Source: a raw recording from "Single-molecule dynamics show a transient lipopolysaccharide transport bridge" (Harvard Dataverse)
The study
The authors use single-molecule TIRF microscopy of bacteria (inferred to be live Escherichia coli) with one dye-labelled subunit of the lipopolysaccharide (LPS) transport machine, LptA to LptE. By general knowledge, these proteins carry LPS from the inner to the outer membrane.

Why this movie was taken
It is one of many recordings made to compare labelled LptC with and without arabinose-induced extra wild-type LptC. This is an uninduced control, without arabinose. Yellow to white is labelled LptC, an inner-membrane-anchored subunit (tag and dye unknown). Blue is cell bodies from one inverted phase-contrast still taken about 26 s earlier and repeated in every frame; it cannot show change and may be offset. Frames are 0.10 s apart, from 0 to 15.2 s, the start of a 51 s recording. The crop is 30.7 µm wide, 0.080 µm per pixel after 2x enlargement. No stimulus is recorded. TIRF lights only the side of each cell next to the coverslip. Images are lightly smoothed and background-subtracted, with fixed contrast and no bleach or drift correction. Spots may bleach, blink or leave the lit zone; some may be dye stuck to the glass. Brightness and spot counts cannot be compared between movies.

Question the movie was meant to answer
How do labelled LptC molecules behave over time when extra LptC is not induced?

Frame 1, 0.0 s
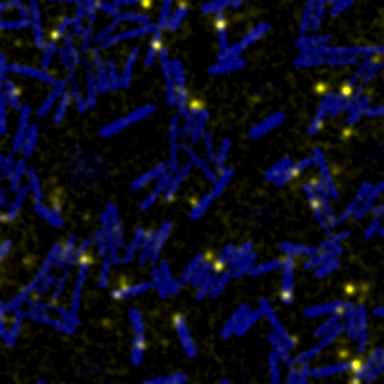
These are rod-shaped bacteria, probably E. coli, whose outer membrane needs a constant supply of LPS made at the inner membrane. From other work, the ABC transporter LptB2FG extracts LPS and passes it to LptC, which is held by one transmembrane helix and reaches into the periplasm. LptA then bridges the periplasm to LptD and LptE in the outer membrane, and ATP hydrolysis pushes LPS along this path. An LptC locked into a complete bridge is tethered to both membranes and should hardly move, while an unassembled LptC should wander in the inner membrane. Following labelled LptC can therefore probe assembly; here no extra wild-type LptC has been induced to compete for transporter sites.

At the start, detectable LptC is sparse: many cells show no clear spot, while others carry one or two, at poles and along their sides. The compact spots suggest molecules that moved little during the exposure, and the fainter haze over some cells could be mobile or out-of-focus LptC. Several bright spots lie off any cell outline, so they may be dye on the glass, or LptC in cells displaced since the earlier phase image. One frame cannot separate bound from diffusing molecules; persistence in place will be the test.

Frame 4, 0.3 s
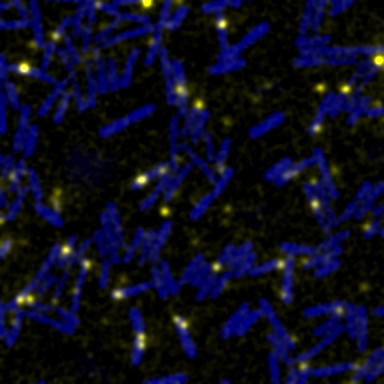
LptC behaves in at least two ways within a third of a second. Some molecules stay put: the spot on a cell in the right half, and one among the packed cells near the lower centre, hold position in every frame, as expected for LptC tethered in a bridge, though 0.3 s is too short to exclude a slow molecule, or dye stuck to the glass. Elsewhere the signal looks mobile. In one tilted cell a compact spot gives way to a haze along the cell body, as a molecule roaming the inner membrane during the exposure might produce. In the lower-left cluster, a spot that appears at 0.1 s shifts by a few tenths of a micrometre per frame, if it is one molecule throughout.

Other spots appear or vanish within a frame or two, and one off-cell spot dims and recovers. New synthesis cannot act this fast, so these are probably blinking, bleaching, or LptC crossing the lit zone; disappearance alone does not show release from the transporter.

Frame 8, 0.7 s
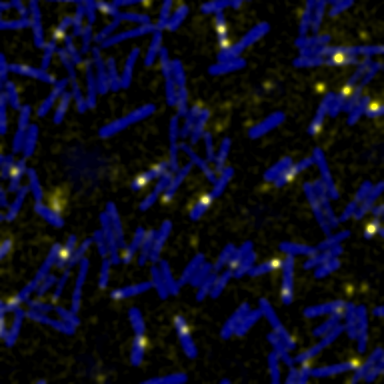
LptC's mobility now separates more clearly, and in one cell it may change state. In the small clump right of centre, LptC begins as a haze along the cell, as a roaming molecule would give, then is compact from 0.5 s and stays within about 0.2 µm. That could be capture by a transporter, but chance slowing or a second dye lighting up would look the same. LptC near the lower pole of the tilted cell left of centre holds its place throughout, the better candidate for a bridge-bound molecule. On a cell in the lower right, a spot creeps roughly 0.4 µm along the cell over 0.4 s, too mobile for a rigid tether but slower than haze-like diffusion.

Both molecules I cited earlier as stationary fade out by about 0.5 s, probably by bleaching or blinking, so they cannot support long-lived binding. Beside an upper-right cell, a spot goes dark from 0.4 s and returns at the same place at 0.7 s, which fits blinking of a fixed dye, possibly on glass.

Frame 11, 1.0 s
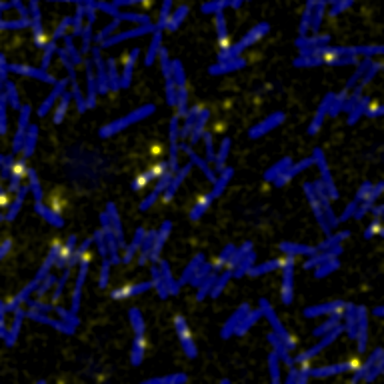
LptC keeps roaming the inner membrane in some cells, while in others it stays in place. The clearest mover, in a cell of the upper-right group, travels about 0.7 µm along the cell axis in 0.3 s with uneven steps. That is too far for a rigid bridge to both membranes, and probably reflects diffusion of LptC outside one; three steps in one direction can occur by chance and do not imply active transport.

The molecule on a cell right of and below centre now reverses. It had crept about 0.5 µm away from the cell's end by 0.6 s, pauses until 0.8 s, then shifts about 0.5 µm back by 1.0 s. Moving out and back within a second is what hindered diffusion would give, so the pause need not have been binding in a complex.

In the right-of-centre clump, LptC smears along the cell again by 0.8–0.9 s and is gone at 1.0 s, which weakens my earlier suggestion of stable capture. By contrast, LptC near the lower pole of the tilted cell, lit since 0.2 s, has kept within about 0.3 µm from 0.4 s, so it remains a bridge candidate, though dye stuck to the glass is not excluded.

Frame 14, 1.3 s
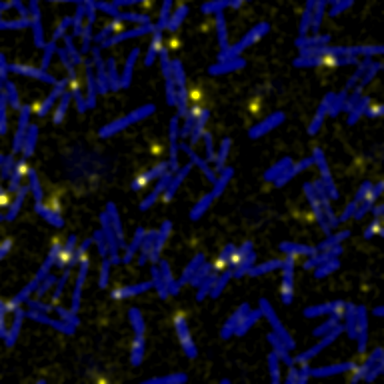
Within a single cell, LptC now shows both kinds of behaviour. Near the lower pole of the tilted cell left of centre, it still holds its place at 1.3 s, while LptC near the cell's other end blurs at 1.1 s and is no longer distinct by 1.2 s. The first remains a bridge candidate; the second may have diffused away or bleached.

Intermediate mobility continues: on a cell near the left edge, LptC creeps about 0.4 µm by 1.2 s, then barely moves. A tether to both membranes should not allow that, so this LptC was probably unbridged while it moved, though the later pause is too short to call capture.

Beside the tilted cell, a spot outside any outline stays equally fixed while it dims, so immobility alone cannot identify a bridge. Other off-cell spots switch on by 1.2 s, and so probably reflect dye blinking or arrival at the glass rather than LPS transport.

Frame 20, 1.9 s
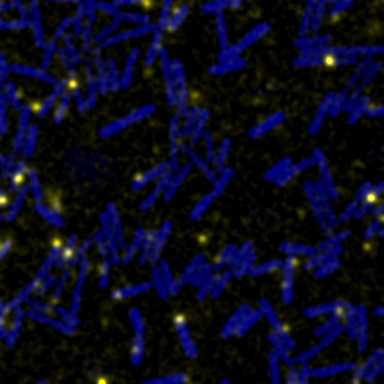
LptC keeps roaming in some cells, and the near-left-edge molecule shows that a pause need not be capture: it holds still until 1.6 s, then moves about 0.7 µm in two steps by 1.9 s. A full bridge should prevent that, so it was probably only hindered, or briefly and incompletely bound.

The main bridge candidate has weakened. LptC near the lower pole of the tilted cell stays bright to 1.5 s, fades at 1.6 s, and only a dim spot returns, about 0.3 µm away. Release, bleaching followed by a second molecule, or a blink could explain this. At the upper pole of a lower-centre cell, LptC brightens at 1.4 s and then stays fixed for 0.5 s, a new candidate, though the pole's membrane could confine it, or the dye could be on glass.

Two molecules, upper right and upper left, go dark for 0.2–0.3 s and return at nearly the same place, which fits dye blinking, so apparent dwell times can underestimate binding. The upper-right one is the molecule that travelled by 1.0 s. It has since wandered within about 0.6 µm and is nearly still at 1.8–1.9 s, so this LptC slowed after roaming. Capture is possible, and dye fixed on the glass from the start is not.

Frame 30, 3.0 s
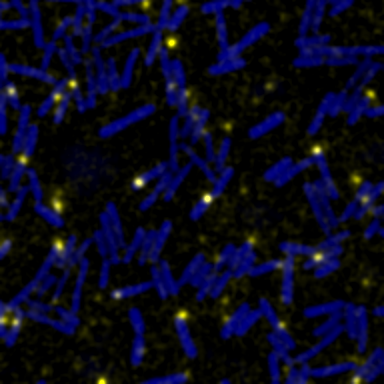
Some LptC keeps to one small patch of membrane while other LptC alternates between moving and pausing. Near the lower pole of the tilted cell left of centre, LptC is bright again at 2.1–2.4 s, dims at 2.7–2.8 s and returns at 3.0 s, always within about 0.4 µm. The fading at 1.6 s therefore no longer suggests release; blinking fits better. This remains a bridge candidate, but confinement at the pole, or successive dyes, could give the same pattern.

The near-left-edge LptC reverses: it lies almost 1 µm back along its path by 2.2 s, pauses, then moves roughly 0.6 µm more by 2.7 s. Both ends of the reversal are lit within the single exposure at 2.1 s, so this is either one fast hop or two molecules. If one, its back-and-forth movement with stops suggests diffusion with hindrance or weak binding rather than a lasting bridge.

In the cell just right of centre, LptC brightens from 2.7 s while shifting about 0.4 µm, and is compact at 3.0 s, as a molecule coming to rest might be. At the upper pole of the lower-centre cell, LptC holds until 2.8 s, nearly 1.4 s since it brightened; signal then lies about 0.4 µm away, just off the pole, at 3.0 s. Release, or replacement by another molecule, could explain this.

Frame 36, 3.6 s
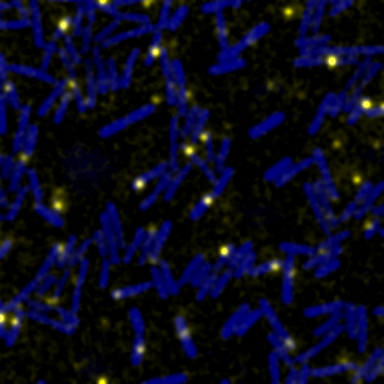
The lower-centre cell carries more than one labelled LptC. One signal just off its upper pole persists to 3.5 s while a second lights about 1.3 µm down the body at 3.4 s; only the lower one remains at 3.6 s. Because both are lit together in two frames, separate molecules blinking or bleaching fit better than one LptC diffusing down the cell, and the earlier polar hold gives no evidence of release.

Elsewhere LptC stays local. The candidate near the lower pole of the tilted cell keeps its place despite dimming, and in a cell just right of centre another holds within roughly 0.2 µm throughout, as a double-membrane tether would require. In the upper-right group, the molecule that roamed before 1.0 s and then slowed lights up again at 3.2 s, within about 0.3 µm of its place at 1.8–2.5 s, and stays there to 3.6 s. This suits capture after diffusion, or another form of confinement. A neighbouring molecule creeps about 1.0 µm from 3.1 s, which resembles hindered diffusion more than a rigid bridge.

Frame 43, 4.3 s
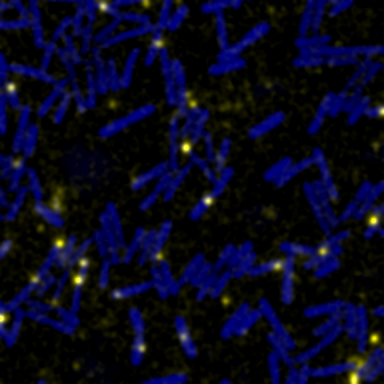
LptC in several cells stays local long enough to suit a bridge to both membranes. In the cell just right of centre, it remains bright and within about 0.2 µm, extending its hold to roughly 1.3 s. In the cell left of the lower-centre cell, another holds equally well near the lower pole for all 0.7 s. On a cell in the lower-left cluster, LptC brightens at 3.7 s and stays put to 4.3 s; arrival in the lit zone, dye recovery or capture could each explain that.

LptC in the lower-centre cell is compact at 3.7 s, lies as two signals along the body at 3.9–4.0 s, fades by 4.2 s, then is visible again mid-body. Several molecules taking turns to light explain this best, with some local movement possible.

The two upper-right molecules vanish between 3.8 and 3.9 s, probably by bleaching or blinking. The tilted-cell candidate fades from 4.2 s without moving away, so its binding time remains unknown.

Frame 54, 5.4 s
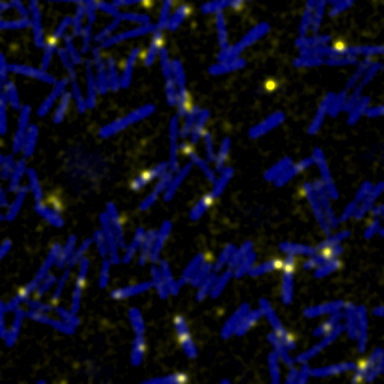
LptC in the cell just right of centre remains the strongest bridge candidate: it stays bright and within about 0.1 µm, now for roughly 2.4 s. Another in the cell left of the lower-centre cell keeps its place near the lower pole for about 1.8 s, though dimmer at times. Both fit a double-membrane tether, but spots on bare glass are just as still, so other confinement or stuck dye remains possible.

The lower-centre cell now often shows two LptC signals at once. One is fixed at the upper pole from 4.7 s, while one about 1.4 µm down the body wanders over roughly 0.5 µm. Two molecules, the lower one loosely held, fit best.

The tilted-cell candidate brightens and fades repeatedly at the same pole, supporting blinking, while a second spot appears about 1.2 µm away and is bright by 5.4 s. Several bright spots outside cells appear only briefly, probably dye blinking or landing on glass, so sudden appearance alone cannot show LptC recruitment.

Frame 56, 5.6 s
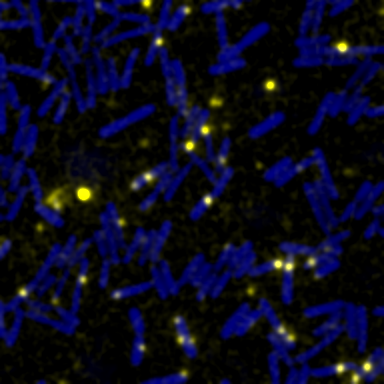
LptC in the lower-centre cell now resolves into three signals: one holds near the upper pole, and two lie about 1.0 µm apart across the body by 5.6 s, the outer one at the very edge of the cell. So this cell carries at least two labelled molecules, and three if the outermost belongs to it rather than to the glass alongside.

In the lower-right clump of cells, one LptC fades while another, about 1.4 µm away, brightens. Both are visible at 5.5 s, so this looks like two molecules rather than a jump. LptC in the upper-right group shifts roughly 0.25 µm, and another near the lower-right corner creeps about 0.4 µm, as hindered, unbridged molecules might.

The bridge candidates just right of centre and in the cell left of the lower-centre cell both hold, now for about 2.6 s and 2.0 s. A very bright spot appears outside any cell outline at 5.6 s. It is probably a dye or protein aggregate reaching the glass, not LptC assembling.

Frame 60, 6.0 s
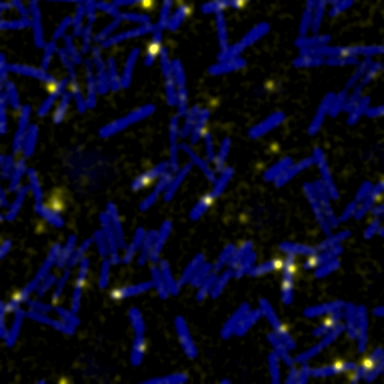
LptC moves again after a pause in one cell of the upper-centre group. It holds within about 0.2 µm from 4.3 to 5.8 s, then shifts about 0.4 µm per frame along the cell and is 0.8 µm away at 6.0 s. Renewed diffusion in the inner membrane fits, after weak or incomplete binding or mere hindrance; a hold of 1.5 s therefore does not prove a bridge. In the upright cell of the lower-right group, LptC lies at the lower pole at 5.8 s, both there and mid-body at 5.9 s, and about 1.5 µm up the body at 6.0 s. That could be fast diffusion blurred by the exposure, or two molecules lighting in turn.

The bridge candidates just right of centre and left of the lower-centre cell still hold, now for roughly 3.0 and 2.4 s. The lower-centre cell loses all three distinct signals, one after another, without clear travel, so bleaching or blinking is likelier than release. The very bright off-cell spot dims at 5.9 s and is gone by 6.0 s, consistent with a transient dye or aggregate.

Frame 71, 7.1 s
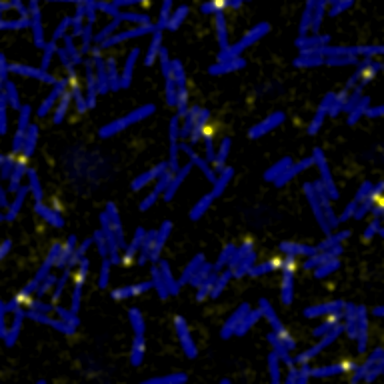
The strongest bridge candidate is lost without any visible change in LptC's mobility. In the cell just right of centre, LptC keeps its place to 6.4 s, about 3.4 s in all, and is gone by 6.5 s with no travel along the membrane. That fits bleaching or blinking better than release followed by diffusion, so 3.4 s is probably a lower limit on its immobility. In the cell left of the lower-centre cell, LptC is almost lost at 6.4–6.6 s but brightens in the same place by 6.9 s. In the tilted cell, the signal that returns at 6.8–6.9 s is the one about 1.1 µm up from the pole; the pole candidate itself is dark from 6.4 s.

In the upright cell of the lower-right group, LptC near the upper end stays put while a second LptC climbs about 0.9 µm toward it between 6.1 and 6.5 s, then falls back. One cell thus holds a still and a mobile molecule at once.

LptC at one pole of a nearly horizontal cell near the lower left drops from a bright spell to a dim signal at the same pole, while another faint signal lies about 1.3 µm along the body at 6.5–6.8 s. Loss of one dye among several explains this more simply than release.

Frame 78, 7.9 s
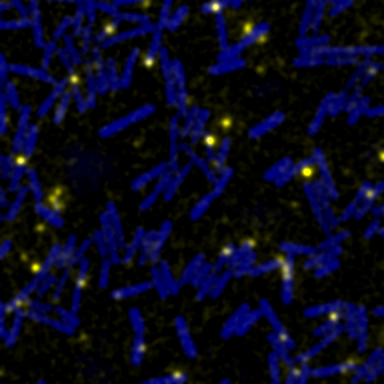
The longest-lived immobile LptC signal sits at one pole of the nearly horizontal lower-left cell, lit in every frame so far, 7.9 s in all, its dim core steady to about 0.1 µm. It has dimmed gradually without going dark, so it may be several molecules rather than one bridge. In the cell left of the lower-centre cell, LptC stays near the lower pole within about 0.2 µm for roughly 4.3 s, with a near-complete loss around 6.5 s. Both fit a bridge to both membranes, though polar confinement, successive dyes or dye on glass could look the same.

Elsewhere, mobility varies. At the edge of the centre group, a bright LptC signal creeps about 0.8 µm from 7.3 to 7.9 s; if it is inside a cell, hindered diffusion fits better than a bridge. In a horizontal cell near the lower right, LptC is compact to 7.3 s and smeared toward the cell's end from 7.5 s, as after a brief hold, or with a second molecule joining.

In the upright cell of the lower-right group, LptC near the upper end stretches along the body, consistent with mobility, while its neighbour at the adjoining cell's tip holds to 7.7 s, then fades nearly in place, probably by bleaching or blinking.

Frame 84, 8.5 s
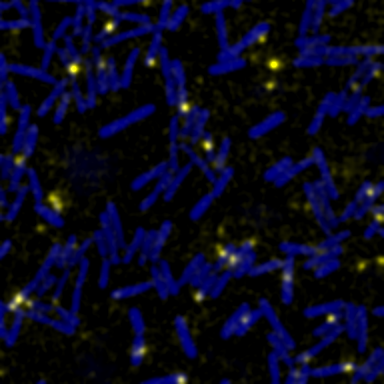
LptC in several cells switches between holding still and moving. In a cell of the upper-left group, it stays put to 8.1 s, dims at 8.2 s, then lies about 0.8 µm away by 8.4 s. Renewed diffusion in the inner membrane fits, if this is one molecule. The reverse occurs in the horizontal cell near the lower right: LptC that was smeared becomes compact near the cell's end from 8.2 s and shifts only about 0.4 µm by 8.5 s. Capture by a transporter, or confinement at the pole, could explain this, but the hold is short.

Left of the lower-centre cell, the long-lasting bridge candidate keeps its site to 8.5 s, about 4.9 s in all. A second LptC lights about 0.9 µm away, at the pole itself, at 8.3 s and is gone by 8.5 s. The two are resolved side by side, so the first need not have moved, and this cell end carries more than one labelled molecule.

In the upright cell of the lower-right group, the upper signal is lost by 8.4 s while a dimmer one remains mid-body, so bleaching, blinking or spreading are all possible.

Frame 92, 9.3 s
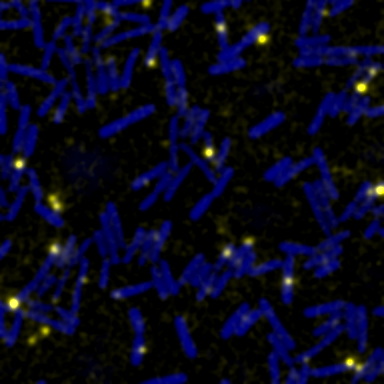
LptC in the horizontal cell near the lower right still lies close to the cell's end. After settling by 8.5 s it keeps within about 0.2 µm to 9.3 s, which supports capture or polar confinement after its earlier smearing. The upright cell just below the right-hand stack keeps its LptC within about 0.3 µm despite a dim spell at 8.8 s, a new bridge candidate.

In the stack above it, LptC brightens while drifting slightly to 9.0 s, then gives way to haze along a cell by 9.2 s, consistent with return to diffusion or with loss of one dye over other mobile LptC.

Left of the lower-centre cell, the long-lasting candidate dims but persists near its site, about 5.7 s in all, with the second signal at the pole no longer visible. The lower-centre cell shows LptC at its upper pole again from 8.6 s, then fades, favouring blinking or repeated polar confinement there.

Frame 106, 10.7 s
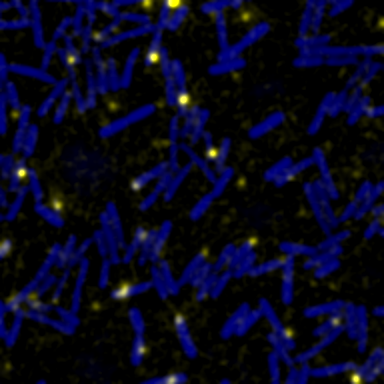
LptC left of the lower-centre cell still holds its site near the lower pole, now for about 7.1 s counting dimmer spells. The pole of the nearly horizontal lower-left cell has been lit longer still, throughout the 10.7 s, with brighter signals joining it at times. Either hold is consistent with a bridge to both membranes, although several or successive dyes, or dye on the glass, could also keep one site lit.

The tilted cell's lower pole lights up again at 10.0 s after about 2.5 s dark, then flickers there. A blink that long, or a fresh molecule reaching the same pole, could explain it, so a dark spell does not end a site.

Other holds end differently. In the upright cell below the right-hand stack, LptC is lost by 9.8 s without visible travel, favouring bleaching or blinking over release. LptC in the horizontal cell near the lower right holds near its end to 10.1 s, when a second LptC about 1.0 µm away is lit as well; only the second is left at 10.2 s, so loss of one dye explains this better than release. Near the left edge, LptC creeps about 0.7 µm by 10.5 s, as hindered, unbridged molecules might.

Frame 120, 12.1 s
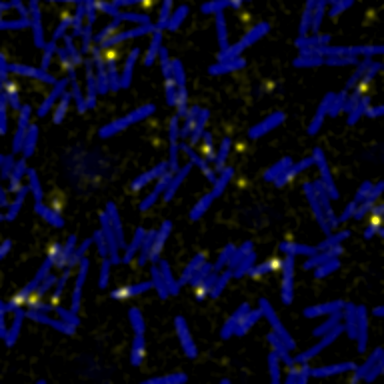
LptC near the lower pole of the cell left of the lower-centre cell does not keep one exact site. Its signal brightens at 10.8–11.2 s and then dims at a place 0.3–0.4 µm nearer the pole, where it stays to 12.1 s. A second molecule joining while the first was lost explains this, as does a small shift of one loosely held LptC; the hold of about 7 s at the first site should not be added to the new one as a single bridge lifetime.

The candidate at the lower pole of the tilted cell also looks weaker: its signal fades and returns over a span of roughly 0.6 µm. Polar confinement, or several labelled molecules, explains that better than one rigid tether.

At the edge of the centre group, LptC creeps about 0.5 µm over 1.4 s, suggesting hindered motion if it is in a cell. In the pair of cells above, LptC stays near their lower end to 11.4 s, then dims as haze spreads along the bodies, as after release or loss of one dye over mobile LptC.

In the clump right of the lower-centre cell, LptC changes from haze to a compact spot by 11.2 s and holds to 11.9 s: possible capture, but brief. It is gone by 12.1 s without visible travel.

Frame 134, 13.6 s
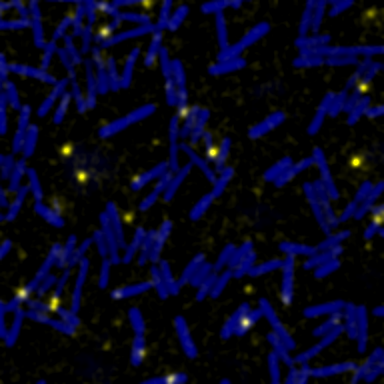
LptC left of the lower-centre cell keeps its newer site near the lower pole to 13.6 s, now about 2.3 s, and a second signal lights beside it at 12.6–13.1 s. Signal has stayed near this pole for about 10 s, but several molecules share it, which explains that span better than one bridge.

In the clump right of the lower-centre cell, LptC is compact again and stays within about 0.25 µm from 12.6 to 13.6 s. Its earlier loss may therefore have been blinking, although renewed capture is possible. By contrast, in the slanted cell at the right end of the lower packed row, LptC holds to 12.5 s, is haze about 0.6 µm along by 12.6 s and is gone by 12.9 s, as after release into diffusion.

At the edge of the centre group, LptC pauses for about 1.1 s, then shifts roughly 0.4 µm by 13.6 s, again arguing against a lasting tether. A bright off-cell dye stays equally fixed from 12.4 s.

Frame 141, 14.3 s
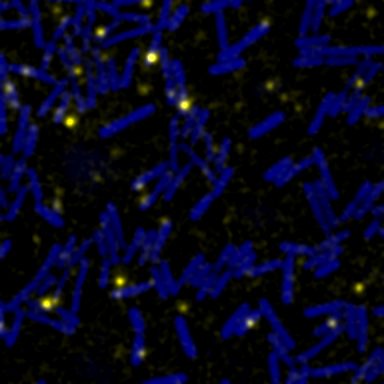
LptC in the pair of cells above the centre group changes mobility again. Near their lower end it gives way to haze along the bodies at 13.8–13.9 s, then a compact signal builds there from 14.1 s and is bright at 14.3 s. A diffusing LptC may have been captured or slowed, but a second dye switching on is equally possible.

In the clump right of the lower-centre cell, LptC dims at 13.7–13.8 s and returns almost in place. Blinking therefore explains its earlier loss better than release and recapture, although its later 0.3 µm drift suggests a loose hold. LptC in the tilted cell flares at 13.9–14.1 s, then lies dimmer about 0.5 µm away, still at the pole, again favouring polar confinement or several molecules.

At the edge of the centre group, LptC fades in place by 14.3 s, probably by bleaching or blinking. Left of the lower-centre cell, LptC keeps its newer site near the lower pole within about 0.1 µm, now for roughly 3 s.

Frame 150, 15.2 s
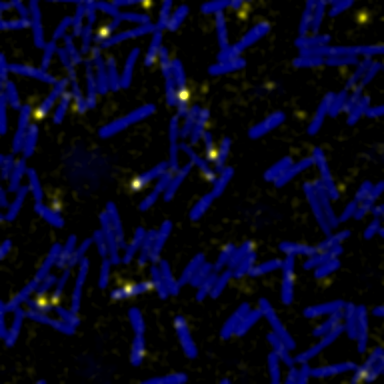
LptC in the pair of cells above the centre group shows how two molecules can mimic one that moves. A second signal lights about 0.6 µm from the first at 14.5 s, both remain to 14.7 s, and only the upper one is left, bright, from 14.9 s. The build-up I noted at 14.3 s therefore gives little support for capture.

Other holds end without travel: LptC in the clump right of the lower-centre cell fades by 14.9 s, and another in the lower-right group by 15.2 s, probably by bleaching or blinking. LptC at the edge of the centre group returns at 15.0 s within about 0.3 µm of where it faded, so that loss was probably a blink. The tilted cell's LptC brightens again at its pole, and the newer site left of the lower-centre cell has held for 3.9 s.

Over these 15 s, uninduced cells contain both nearly immobile and roaming LptC, with intermediate creeping and pauses. Most signals followed on cells shift more than fixed dye on the glass does, so tightly held LptC is a minority of what can be tracked. Bridge-bound and free or weakly held pools would explain this, but position alone cannot prove bridging, and bleaching hides true lifetimes.

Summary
From other work, LptB2FG extracts LPS from the inner membrane and passes it through LptC and LptA to LptD and LptE in the outer membrane [PMC9972910]. LptC in a complete bridge should hardly move; unassembled LptC should diffuse in the inner membrane.

LptC showed both behaviours throughout. In an upper-right cell it travelled about 0.7 µm within 0.3 s by 1.0 s, then slowed and stayed within about 0.6 µm to 3.8 s, with dark gaps. Near the left edge it paused until 1.6 s, moved by 1.9 s and was almost 1 µm back by 2.2 s. Just right of centre it held within 0.2 µm for about 3.4 s, then vanished at 6.5 s without travel. One pole of the nearly horizontal lower-left cell stayed lit in every frame, fading slowly. Left of the lower-centre cell, LptC persisted near one pole from 3.6 s, but the site shifted 0.3–0.4 µm at about 11.2 s and a second molecule appeared twice, so this is not one 11.6 s bridge.

Several apparent jumps, as in the lower-centre cell at 3.4 s, were separate molecules lit together. Many holds ended in place, probably by bleaching or blinking.

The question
The movie answers partly. Without induced extra LptC, labelled LptC is heterogeneous: some stays nearly still for seconds, some roams, and some creeps or pauses. Of 181 signals followed for at least 0.5 s on cells, about 15% kept to a spread under 0.08 µm, against 73% of 89 off cells, so most LptC that can be tracked moves more than fixed dye does, though tracks may join neighbouring molecules and very fast LptC is missed. The hold just right of centre (3–6.4 s) shows persistence; 0.7–1.0 s and 1.6–2.7 s show movement. A bridge-bound pool alongside free or weakly held LptC would fit, but the stillest signals are no stiller than dye on glass, and polar confinement and successive dyes remain alternatives. The movie cannot give pool sizes, true binding lifetimes, or the effect of induction.

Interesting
1. LptC signal persists or recurs at certain poles. The nearly horizontal lower-left cell's pole never goes dark in 15.2 s, while the tilted cell's pole relights repeatedly, even after about 2.5 s dark before 10.0 s. This could reflect polar retention, a cluster of molecules, or just geometry, blinking or stuck dye. Confidence: high in the pattern, low on cause. Test: map positions in many cells against a freely diffusing inner-membrane protein.

2. LptC pauses and moves again, as near the left edge by 1.9 s and in the upper-centre group, where a 1.5 s hold ended at 5.9 s; the upper-right molecule did the reverse. These could be short-lived, incomplete complexes or hindered diffusion. Confidence: moderate that motion is uneven, low on cause. Test: faster tracking with a transporter-binding LptC mutant and LptA depletion.

3. Cells differ: the isolated cell left of the upper centre shows no clear LptC spot throughout, and the one right of centre only brief ones, as at 10.3–10.4 s, while the lower-centre cell has at least two at 5.6 s. Expression, labelling, earlier bleaching or poor contact with the lit zone could explain this. Confidence: moderate in the difference, low on cause. Test: whole-cell imaging with dense labelling.

